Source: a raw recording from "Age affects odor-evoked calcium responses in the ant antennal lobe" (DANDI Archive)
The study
The authors image odour responses in the antennal lobe of living clonal raider ants (Ooceraea biroi, line B), comparing nurse-like ants about two weeks old with forager-like ants about two months old. Five general odorants, two alarm pheromones and the paraffin oil solvent were given; odours were at 3% or 48%.

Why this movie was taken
It is one of many recordings in that collection, not chosen for what it shows. A 15-day-old worker receives 3% 3-hexanone, a general odorant, triggered from 2.4 to 7.4 s. GCaMP6s reports calcium in Orco-positive olfactory sensory axons in the glomeruli. Right antennal lobe; up is lateral, right is anterior. Top row: mean of 4 planes 25-70 µm deep; bottom row: 85-130 µm. Left: fluorescence, with contrast set separately for each row. Right: dF/F against the first 3 volumes (dark grey no change, brighter a rise, black a fall). 40 two-photon volumes, 1.21 s apart, 0 to 47.18 s; 0.385 µm per pixel. Only 8 of 33 planes are used, so some glomeruli are missed. Planes are aligned in x and y only: depth shifts can cause flicker or lobe-wide mottling, and bleaching slow dimming.

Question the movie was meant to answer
Does calcium in the glomeruli change around the 3-hexanone stimulus, and if so where, when and in which direction?

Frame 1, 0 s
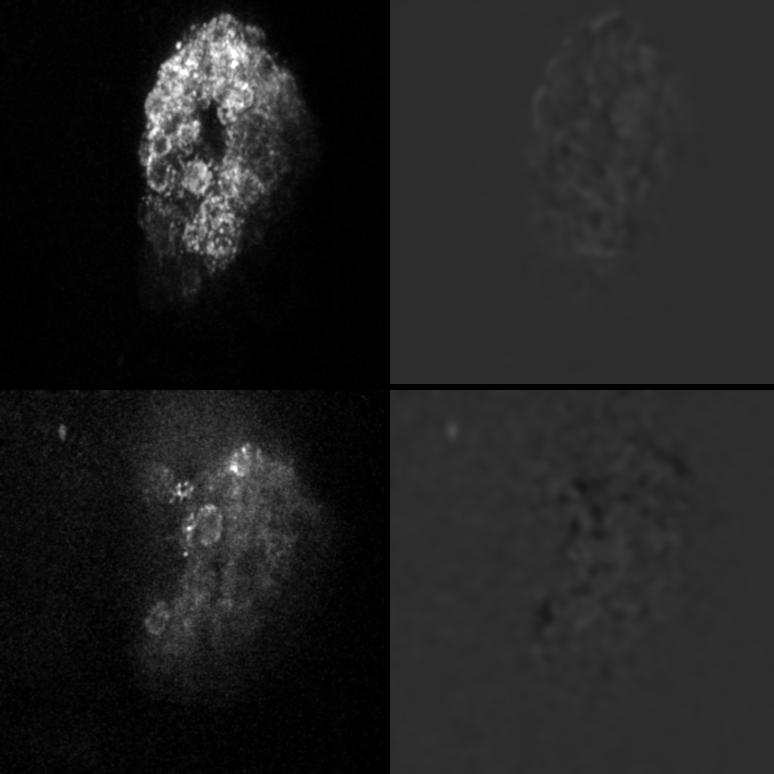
The olfactory sensory axons are at their pre-odour baseline. Each Orco-positive neuron in the antenna typically uses one odorant receptor subunit together with the co-receptor Orco. In insects, neurons sharing a receptor generally send their axons to the same glomerulus, where they drive projection neurons and local interneurons. Clonal raider ants have about 500 glomeruli, so an odour can be encoded by which ones become active. When odour opens the receptor channels, spikes reach the axon terminals and calcium enters, and GCaMP6s reports this presynaptic input over roughly seconds.

In the shallow planes, labelled terminals form densely packed, granular glomeruli around a dark centre that is probably poor in Orco axons. Several posterior glomeruli have bright rims and dimmer cores, suggesting that terminals concentrate in the outer shell. The deeper planes are dimmer, with a large rimmed glomerulus on the posterior side and a smaller one further medial. This resting brightness reflects sensor amount and depth as well as calcium, so it does not rank activity.

No glomerulus stands out in dF/F, though this volume is part of its own baseline. The test is whether 3% 3-hexanone, from 2.4 s, recruits a few glomeruli, many or none, or lowers calcium in some.

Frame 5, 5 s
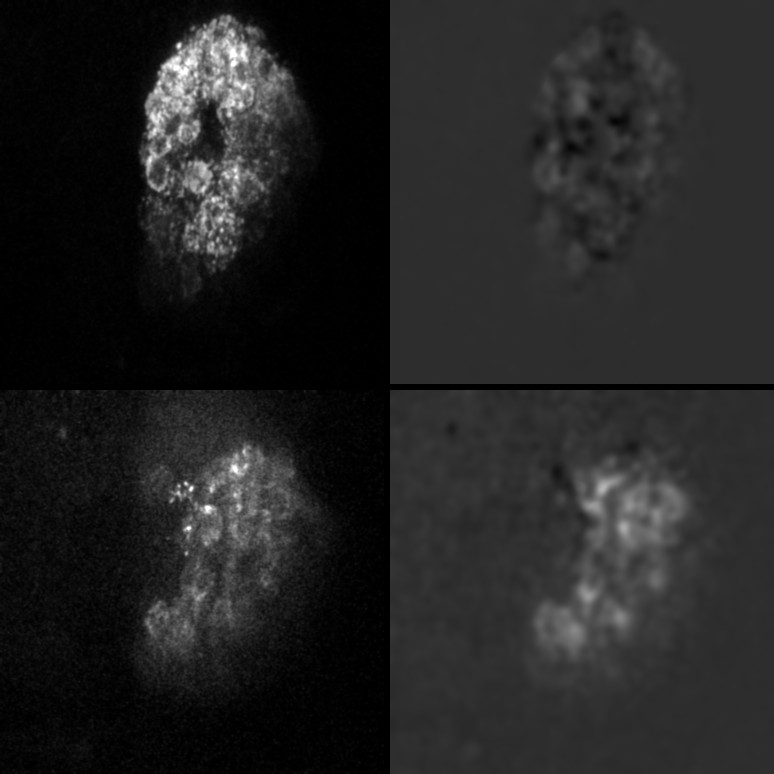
Sensory axons in the deeper lobe are now taking up calcium, probably because 3-hexanone has activated their receptors and spikes are reaching the terminals. The 4 s volume showed only patchy flicker; by 5 s dF/F has risen clearly in an anterior-lateral group and a medial-posterior group, with smaller patches between them. The lag of about 1-2.5 s after the trigger probably includes odour travel to the antenna as well as GCaMP6s rise time and volume sampling.

Several anterior responders brighten as rings around weaker cores, which fits terminals concentrated in the outer shell. In the shallow planes, small rises and falls are intermixed, with no comparable response, so the input looks regional rather than lobe-wide.

The large rimmed posterior glomerulus changes its outline, so a depth shift probably contributes there. The mainly positive, clustered rise is harder to explain by movement alone, but its persistence needs testing. The shallow dark patches are not good evidence of inhibition.

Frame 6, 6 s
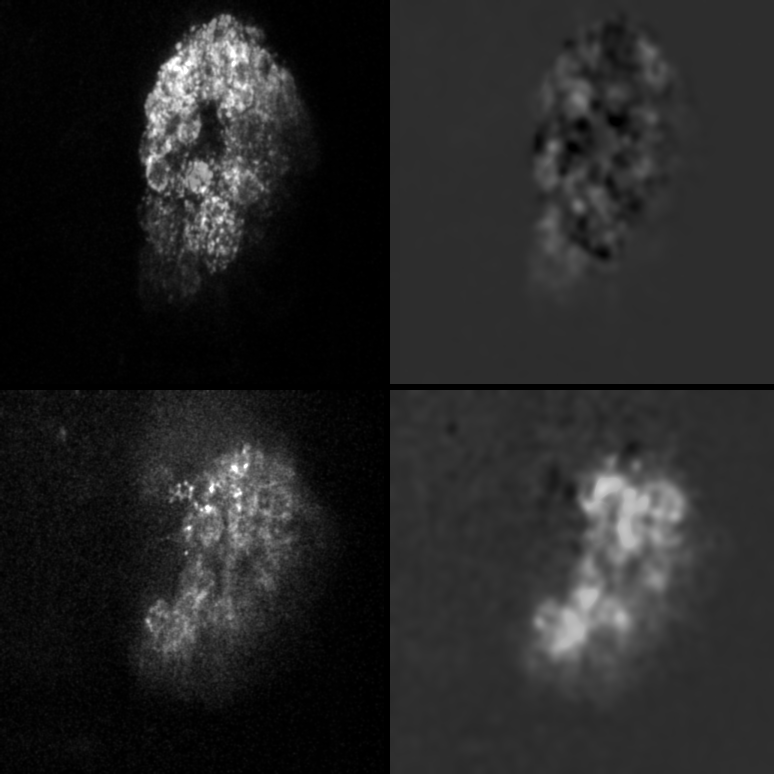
Calcium is still building in the deeper sensory axons while 3-hexanone is on, most likely because continued receptor firing loads the terminals faster than they clear calcium, with GCaMP6s summing the spikes. The sites that rose at 5 s have strengthened greatly instead of fading like flicker: the anterior-lateral and medial-posterior groups are both far above baseline, with a weaker bridge between them. The most anterior responder keeps its ring and weak core, while the terminals just posterior to it now form a strong, merged band, probably several adjacent glomeruli blurred together by averaging planes.

Movement also contributes. Bright puncta have shifted in the deeper fluorescence, the posterior rimmed glomerulus has changed outline again, and shallow rises and falls have both deepened. The gain at any one glomerulus is therefore uncertain. A faint rise at the shallow medial-posterior margin could be recruited terminals or deeper tissue entering these planes. The shallow falls remain poor evidence of inhibition.

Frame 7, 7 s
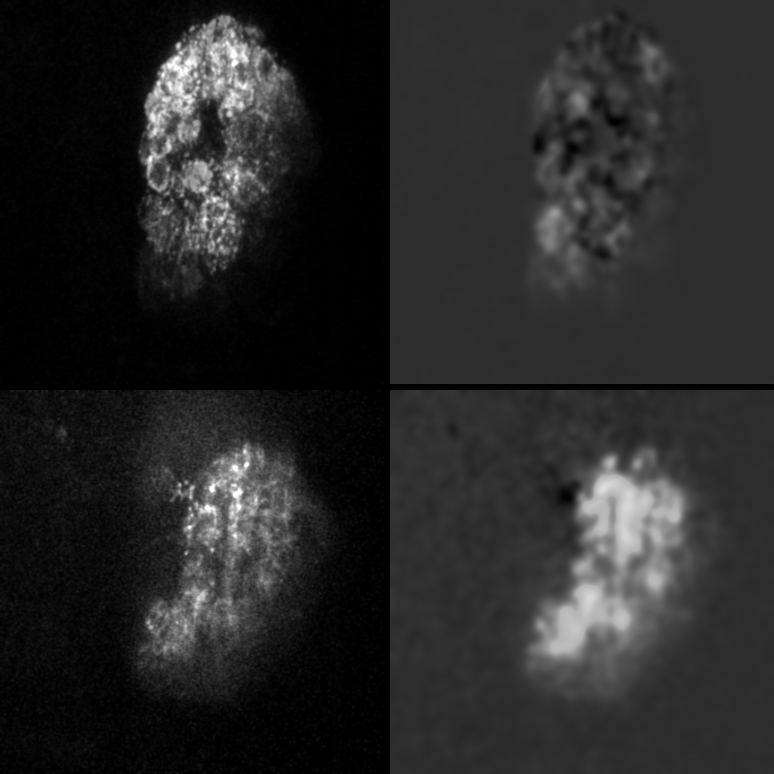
Calcium keeps accumulating in the sensory axon terminals as the 3-hexanone pulse nears its end, and the input now spreads over more of the deeper lobe. In the anterior-lateral group the terminals have risen further and joined into an arch that reaches medially, with two small sites on its lateral edge now clear. The medial-posterior group has also broadened, and the bridge between the groups is slightly stronger. Weaker inputs have probably taken longer to become visible, although averaged planes and scattered light could also merge neighbouring glomeruli.

The shallow medial-posterior rise has become a distinct patch. It lies almost directly above the deeper medial-posterior responders, so it may be the upper part of the same glomeruli, which favours odour input, though a depth shift remains possible. Two other shallow spots, posterior-lateral to the dark centre and at the anterior-lateral margin, have also risen since 5 s, by about 40% and 30%. Both also rise when this ant smells an alarm pheromone, so they may be broadly tuned glomeruli or displaced tissue; the patch does not.

Beside the lateral responders, the dark spot deepens as bright puncta shift a few micrometres without losing overall brightness, so movement explains it better than inhibition does.

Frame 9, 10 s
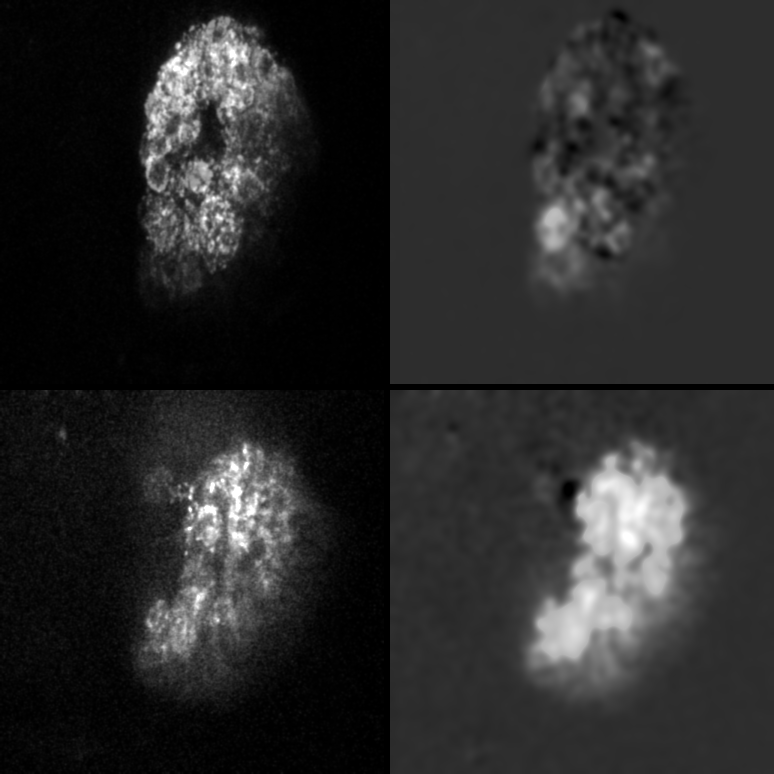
Calcium in the deeper sensory axon terminals is still rising although the odour trigger ended at 7.4 s, so influx and sensor binding still outpace recovery. Odour lingering in the delivery line or around the antenna probably keeps receptors firing, and slow GCaMP6s kinetics would delay the peak further, but the movie cannot separate these causes.

The anterior-lateral group gains most, with its strongest site at the medial end of the central band. The most anterior responders, earlier ring-like, have largely filled in, so their cores probably contain responsive terminals too, though blur from adjacent planes could do the same. The medial-posterior group and the bridge also strengthen, in the same places as before, which favours growing input to glomeruli already recruited.

In the shallow planes, the medial-posterior patch has become a compact, glomerulus-sized rise that strengthened at each step, making odour input more likely than movement alone. Other shallow changes remain mixed, and no convincing inhibition appears.

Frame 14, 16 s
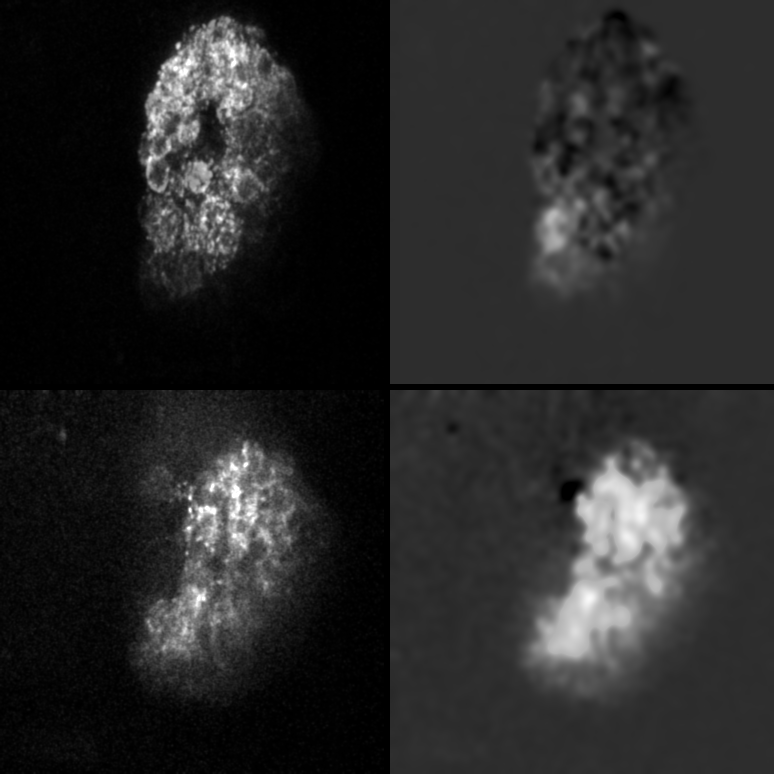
Calcium in the sensory axon terminals has passed its peak and is slowly recovering, so clearance now exceeds influx. The deeper response holds a plateau from about 10 to 13 s, then ebbs. By 16 s it is still far above baseline, about 8 s after the trigger ended. That is long for GCaMP6s decay alone, so lingering odour or prolonged receptor firing probably contributes. Release from internal stores is another candidate: in fruit flies, a 5 s odour pulse recruits stored calcium in these terminals, and the signal lasts tens of seconds [PMC3226658].

Recovery is uneven. Part of the bridge and the medial edge of the anterior-lateral group fade most, reopening gaps between glomeruli, while the central band and the lateral end of the medial-posterior group stay strong. The latter is brightest around 13 s, later than most surrounding sites, although much of the deeper lobe brightens in that same volume, so a depth shift may exaggerate the delay. Weaker inputs probably drop out first, leaving the most strongly driven glomeruli.

The shallow medial-posterior patch also fades, matching the deeper glomeruli below it, which supports odour input. Shallow falls elsewhere are more widespread, but bleaching and depth shift explain them as well as inhibition.

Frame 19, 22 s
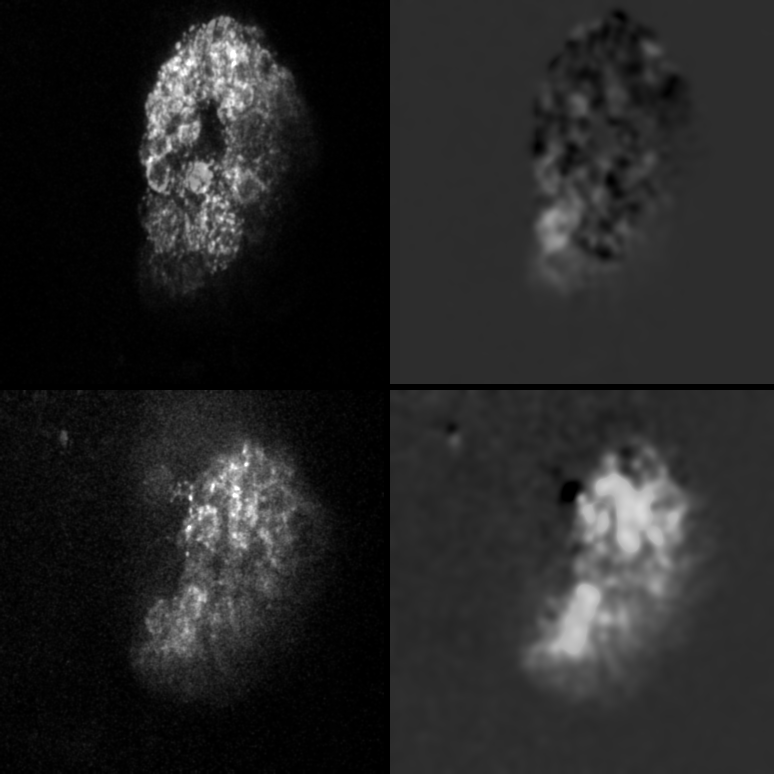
Calcium is draining steadily from the deeper sensory axon terminals, with no second rise, and the response is narrowing to its most persistent inputs. By 22 s, the anterior-lateral group has thinned to a hooked central band, and the medial-posterior group to a narrow strip. Terminals flanking both have faded, and the bridge is now only weak and patchy.

Uniform decay would also make weak inputs disappear first, so fading alone does not show different kinetics. The posterior flank of the anterior-lateral group was about as strong at 16 s as the middle and medial parts of the strip and has since fallen further, which suggests that recovery differs between glomeruli. The flank lies beside tissue that is shifting, however, and the strip's brighter lateral end has lost about as large a share, so this evidence is modest. Receptors more sensitive to 3-hexanone may keep firing on residual odour, or heavily loaded terminals may clear calcium more slowly; a near-saturated sensor could also mask early decline.

Medial-posterior fluorescence dims too, and its rimmed outlines re-emerge as the response wanes. The shallow patch fades further, in step with the deeper tissue. Shallow falls stay mottled and vary between volumes, so they still do not establish inhibition.

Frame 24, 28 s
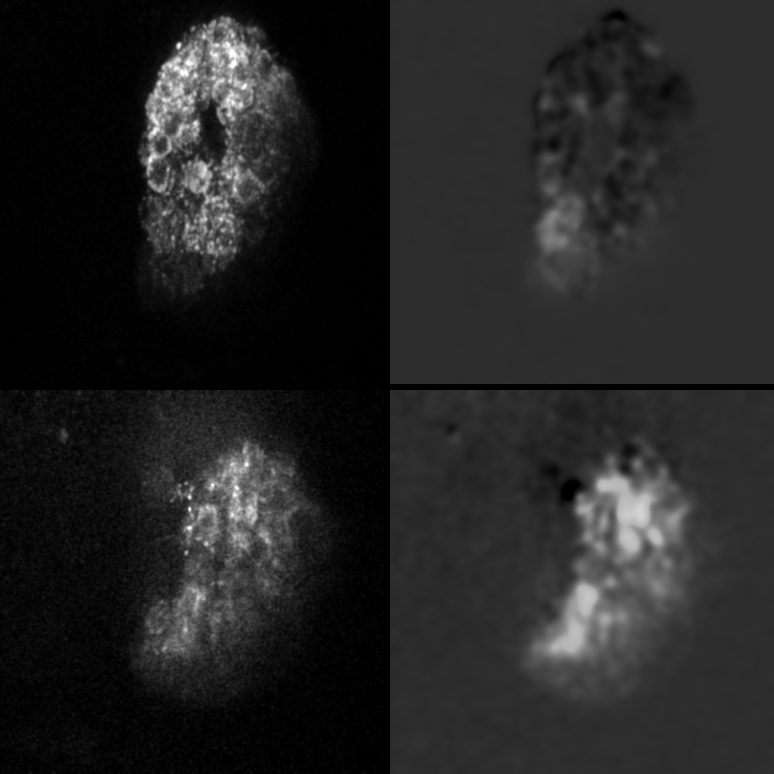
Calcium is still draining slowly from the deeper sensory axon terminals, yet about 20 s after the odour trigger ended, the same two groups remain well above baseline. The anterior-lateral band is dividing into compact, glomerulus-sized spots, with two oval ones persisting at its medial end. The medial-posterior strip develops a waist at about 25 s, which deepens by 28 s as the tissue on either side stays stronger. It therefore probably contains at least two strongly driven glomeruli, although depth shift affects how clearly they separate. Such persistence goes beyond sensor decay alone, and still suggests residual odour, prolonged receptor firing or slow calcium clearance.

In the shallow planes, the mottling smooths abruptly between 25 and 27 s across much of the lobe, and the glomerular texture comes to resemble its starting pattern more closely. Synchronous recovery from inhibition is less likely than the tissue returning toward its starting depth, so movement explains that mottling best. A slower, lobe-wide dimming continues underneath and fits bleaching. The medial-posterior patch survives this shift, which supports a real odour response; it is C-shaped around a weaker core, as it already was by 22 s.

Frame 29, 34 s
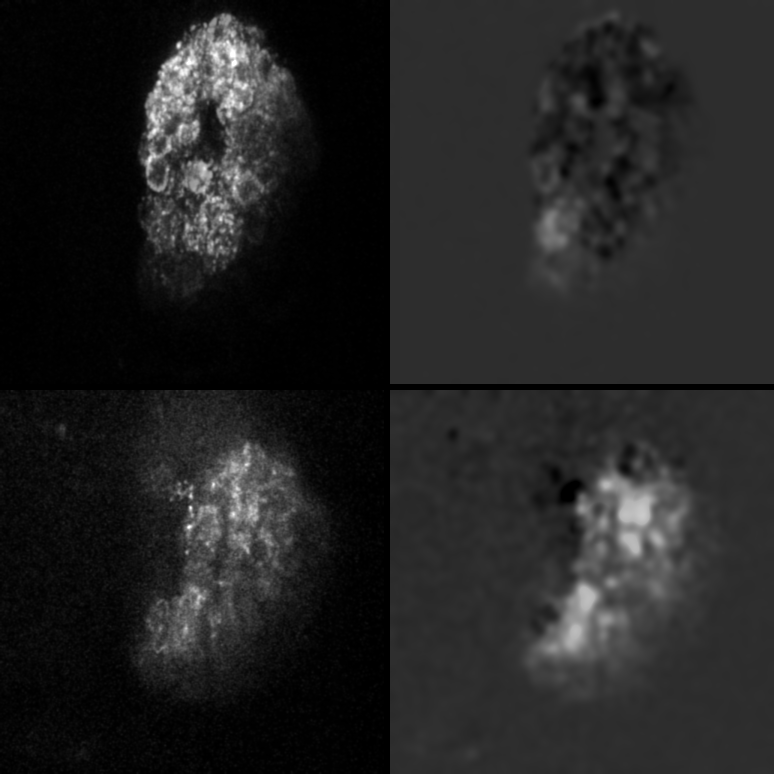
Calcium continues to drain from the deeper sensory axon terminals, but the best-driven glomeruli have still not recovered more than 26 s after the trigger ended. Since 28 s the loss has been nearly uniform: the compact centre of the band, both oval spots, the posterior-lateral arm and the medial-posterior strip have each given up roughly a quarter of their remaining signal. The compact centre stays strongest because it started highest. Only the posterior flank has lost clearly more, and it borders shifting tissue. Shared decay at this stage fits a common cause, such as odour slowly leaving the antenna or similar calcium clearance in all these terminals, better than receptors switching off one by one.

The strip now separates into distinct spots, which fits several adjacent glomeruli rather than one.

In the shallow planes, the widespread falls return from 29 s and partly ease by 34 s, while the deeper decay stays comparatively smooth. That reversal favours depth movement over inhibition. The medial-posterior patch is weaker but keeps its C-shape around a dim core, so its terminals may be concentrated in an outer shell, or the averaged planes may cut through it unevenly.

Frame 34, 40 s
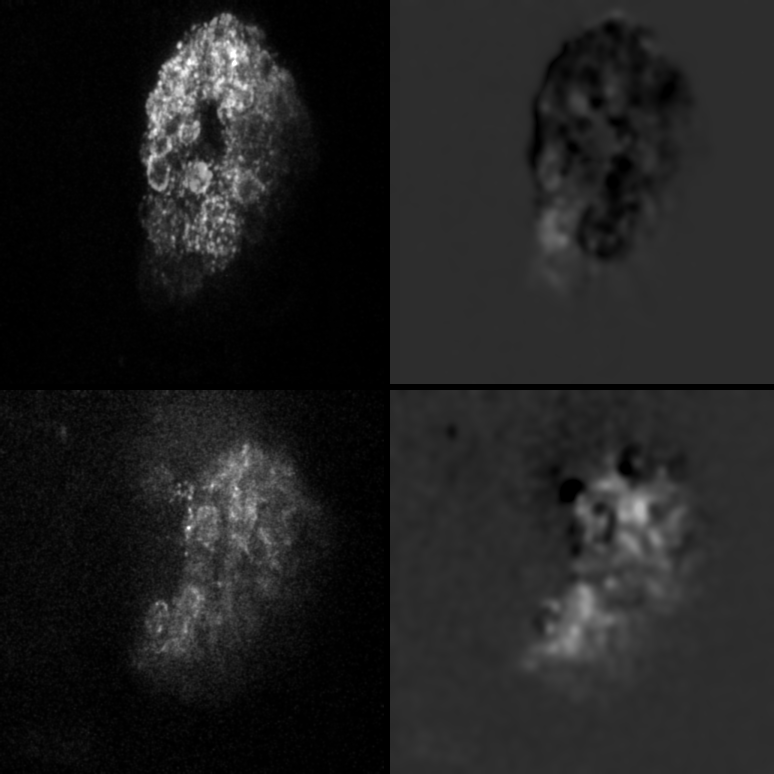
Calcium in the deeper sensory axon terminals continues toward baseline, and now even the most persistent inputs are giving way. The compact centre of the anterior-lateral band, little changed from 34 to 38 s, dims and narrows, with two adjacent spots apparent at 39 s. It may therefore contain two glomeruli, or one with uneven terminals. Both oval spots and the medial-posterior strip also fade, but both groups stay above baseline about 33 s after the trigger ended.

Much of the loss comes as one step between 38 and 39 s, shared by the band and the lateral end of the strip, so I would not read it as receptors suddenly falling silent. The average shallow signal drops in the same step, while a dark cleft deepens within the rimmed glomerulus just posterior to the anterior-lateral band and two rimmed outlines sharpen in the medial-posterior fluorescence. Declining calcium would unmask those rims, but depth movement probably produces most of the step.

The shallow medial-posterior patch is now faint, again following the deeper response. A dark edge spreads along the lobe's posterior-lateral border at 40 s and indicates displacement, so the broad shallow falls still do not show inhibition.

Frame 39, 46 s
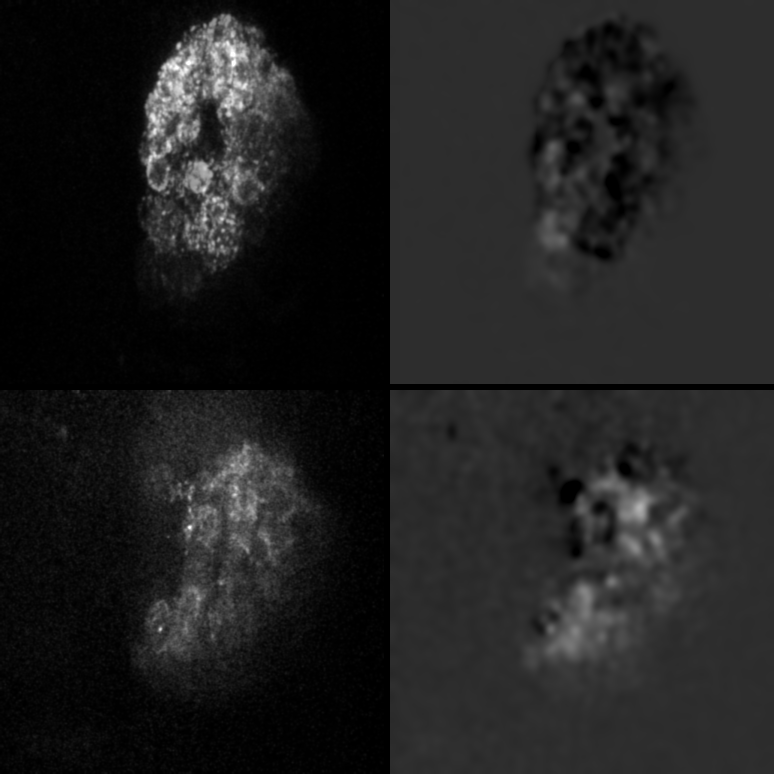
Calcium in the deeper sensory axon terminals is still draining, but slowly, and the response has not fully recovered about 39 s after the trigger ended. Since 41 s the band's centre, both oval spots and the medial-posterior strip have all slipped a little, by roughly a tenth to a sixth; the centre, still about 70% above baseline, remains the strongest site and the strip has become a diffuse, low patch. The largest local fall is in the rimmed glomerulus just posterior to the band, where dark gaps deepen between its outlines, so displacement contributes there. The abrupt step seen at 38-39 s has not been repeated, which supports movement rather than receptors falling silent.

The shallow medial-posterior patch stays just above its surroundings. The dark posterior-lateral edge largely vanishes by 41 s, as displacement would predict, while the mottled falls remain on top of a slow lobe-wide dimming and give no clear inhibition. If the deeper planes bleach similarly, their residual calcium is, if anything, understated.

Overall, 3-hexanone probably drives a regional set of glomeruli, mostly deep: calcium rises by 5 s, plateaus at about 10-13 s and recovers slowly.

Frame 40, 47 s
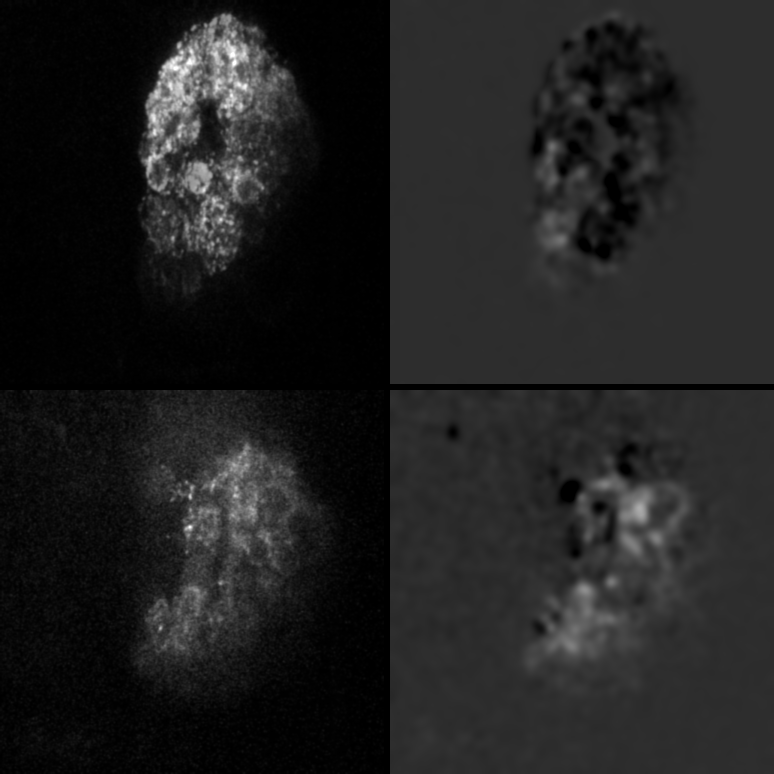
Calcium in the sensory axon terminals has not measurably recovered further in this last 1.2 s. The compact centre of the anterior-lateral band and the diffuse medial-posterior patch remain above baseline, almost 40 s after the trigger ended.

At the anterior end of the anterior-lateral group, a faint rim that was already traced in part at 42 and 45 s now closes into a nearly complete ring around a weak core, joined to the band's centre. It resembles the ring-shaped early responders, so it may be residual calcium in shell-concentrated terminals. I would not call it renewed firing: it is weak, about 20% above baseline, and it comes and goes between volumes as the outlines of the deeper rimmed glomeruli change, so small depth shifts probably carry that glomerulus's rim in and out of the averaged planes.

Dark patches along the anterior-medial part of the shallow lobe deepen slightly in the same volume, while the medial-posterior patch beside them persists. This again fits movement better than inhibition. The recording ends before full recovery, so the response's total duration is unknown.

